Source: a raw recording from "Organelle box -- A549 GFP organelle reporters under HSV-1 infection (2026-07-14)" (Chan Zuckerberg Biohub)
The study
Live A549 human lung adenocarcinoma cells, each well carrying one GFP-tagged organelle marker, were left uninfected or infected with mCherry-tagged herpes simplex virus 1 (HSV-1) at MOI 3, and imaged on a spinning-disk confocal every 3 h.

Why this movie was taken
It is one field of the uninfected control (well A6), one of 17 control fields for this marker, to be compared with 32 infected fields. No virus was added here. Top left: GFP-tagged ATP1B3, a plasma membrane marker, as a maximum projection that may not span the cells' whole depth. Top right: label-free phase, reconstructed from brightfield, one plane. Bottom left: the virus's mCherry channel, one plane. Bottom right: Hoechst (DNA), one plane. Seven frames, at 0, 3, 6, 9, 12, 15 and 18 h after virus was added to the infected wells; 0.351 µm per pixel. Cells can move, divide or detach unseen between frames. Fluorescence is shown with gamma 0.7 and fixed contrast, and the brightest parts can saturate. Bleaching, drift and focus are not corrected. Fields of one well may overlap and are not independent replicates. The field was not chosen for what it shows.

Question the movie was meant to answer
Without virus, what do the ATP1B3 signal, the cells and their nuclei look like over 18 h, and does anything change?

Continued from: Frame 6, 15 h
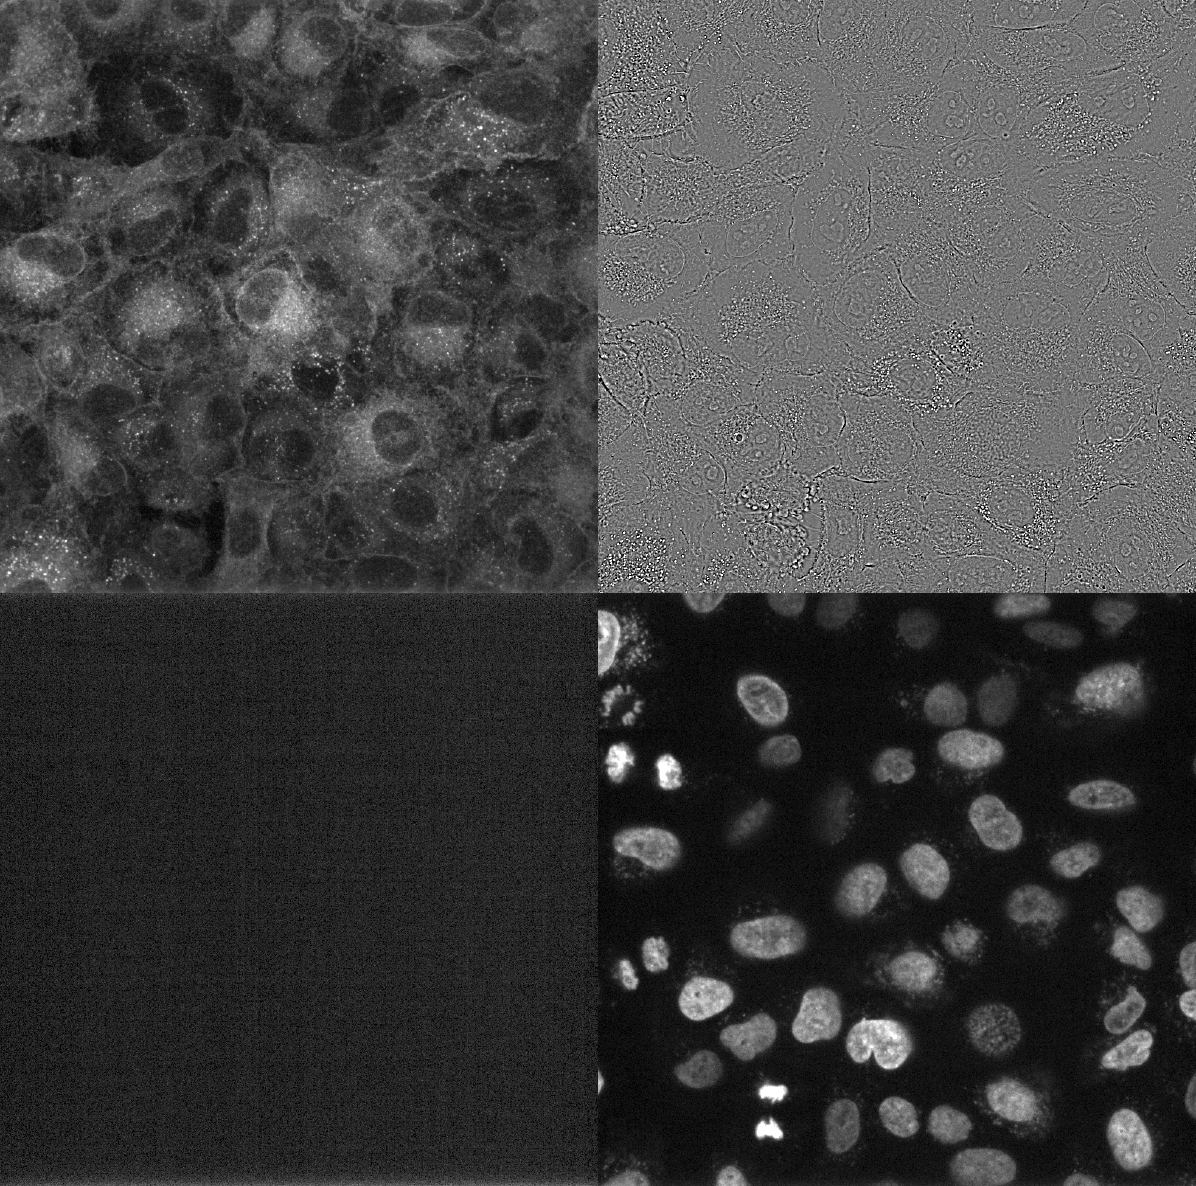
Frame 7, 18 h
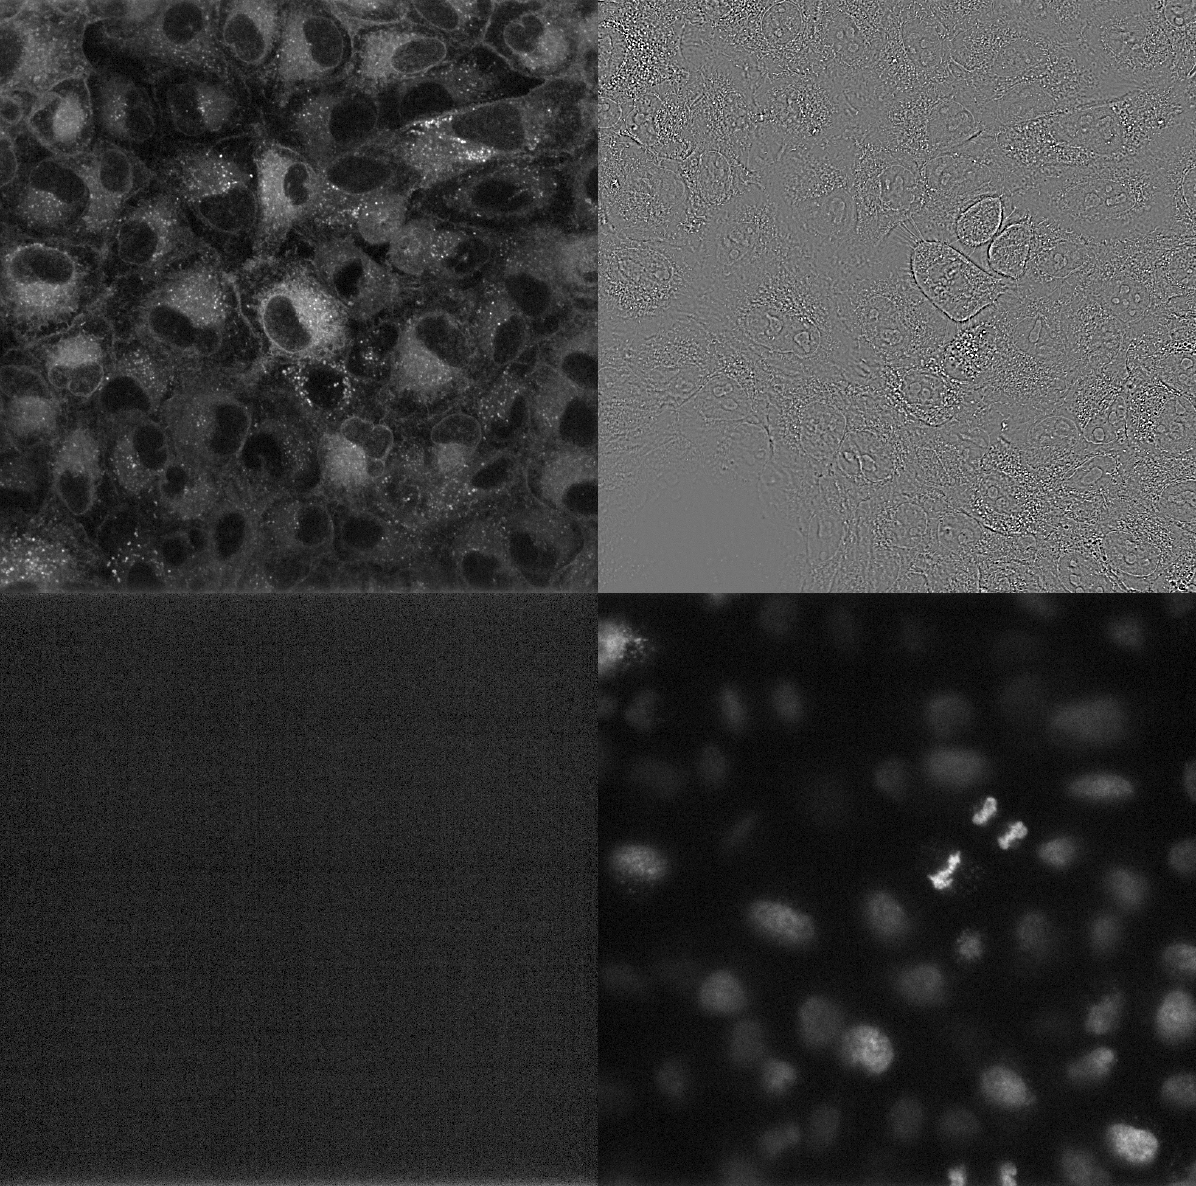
Cells go on dividing in the closed sheet. Near its centre, a tight metaphase plate sits in a sharply outlined, rounded cell with thin fibres, probably retraction fibres anchoring it. Beside it, two short DNA bars lie in separate rounded cells, fitting late telophase with cytokinesis nearly done. A nucleus with a groove lay there at 15 h and probably divided, so an irregular outline again did not block mitosis. Another pair straddles the lower edge.

The large, bright-rimmed nucleus in the upper left has been replaced by two smaller ones, and ATP1B3 now outlines two cells, so it probably divided. Where the finely granular nucleus lay, two strongly expressing cells now each hold a smaller nucleus, supporting the prophase reading; one looks lobed with a small separate fragment, perhaps a micronucleus. Two small nuclei also lie where anaphase bars were. The long-lived clumped nucleus remains.

Interphase nuclei look dim and blurred, while tall mitotic cells are crisp and phase is blank in one corner, so the focal plane is probably higher or tilted. ATP1B3 also falls by about a third, but three other uninfected fields show neither change at 18 h, so focus is the likelier cause than biology. ATP1B3 still marks borders, perinuclear pools and puncta. With mCherry at background, 18 h without virus brought gap closure, crowding and division, with no sheet-wide loss of cells.

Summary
These A549 cells form an adherent sheet of lung tumour epithelium. From other work, β subunits such as ATP1B3 help bring the Na,K-ATPase to the plasma membrane, where it maintains ion gradients (PMC8192048). At 0 h the sheet was subconfluent, with ruffled and spiky edges along a gap. Cells spread and migrated inward: free space fell from about 19% of the field to 10% at 3 h, 2% at 6 h and none at 9 h. One cell carried its nucleus toward the gap behind a ruffled front, and probably entered mitosis there by 12 h. A smooth, oval rim at 6 h fits contractile tension, though actin was not labelled.

Cells divided before and after closure: probable anaphase or telophase appeared at 0 h, a chromosome ring and several likely new daughter pairs at 12 h, several mitotic figures at 15 h, and metaphase and telophase at 18 h. Visible nuclei rose from roughly 30 at 0 h to roughly 50 at 15 h, through division plus immigration and partly through better focus. ATP1B3 persisted at borders, in perinuclear pools and in puncta.

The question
The movie answers this partly. Uninfected cells do change: they close the gap, crowd and divide, without sheet-wide cell loss. Three other uninfected fields examined also closed their gaps almost fully by 18 h. By contrast, in one infected field free space grew from about 14% to 50%, ATP1B3 signal in the cells fell by about 70%, and mCherry appeared. Here ATP1B3 seams form at new contacts, and bright puncta drop by about 70% by 3 h and barely recover. The other uninfected fields share that drop, and a uniform 10% dimming cannot produce it, so it belongs to the control's baseline, cause unknown. The lower ATP1B3 signal, prominent perinuclear pools and dim nuclei at 18 h are probably focus effects, since those three fields do not show the dimming. Most nuclei stay oval; some are lobed, clefted, indented or mitotic, so these features alone cannot indicate HSV-1. mCherry stays at background throughout. Four fields still cannot establish the control's full range.

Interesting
1. A small, clumped nucleus persists from 0 to 18 h, apparently the same one, losing arm-like projections between 6 and 9 h. It could be a failed mitosis followed by slippage, or a dying or engulfed cell. I am confident it persists, but not of its fate. Imaging every 5 minutes with H2B, cyclin B1 and caspase reporters would separate these.

2. Cells keep dividing after the sheet closes, which suggests weak contact inhibition; confidence is moderate. Mitotic figures are most obvious at 15 h, but probable divisions also fell between 9 and 12 h, and other uninfected fields show them at varied times, so synchrony has little support. FUCCI reporters, counts across independent wells and plating at several densities would test it.

3. Fine Hoechst-positive specks surround many nuclei, clearly at 9 and 15 h, and in other uninfected fields too. Around one nucleus they share vesicle-rich cytoplasm with bright ATP1B3 puncta, which hints at lysosomes. They could also be mitochondrial nucleoids, ingested DNA or mycoplasma. I am fairly sure they are real, unsure what they are. TFAM and LAMP1 co-labelling, DNase treatment of fixed, permeabilised cells and mycoplasma PCR would help identify them.

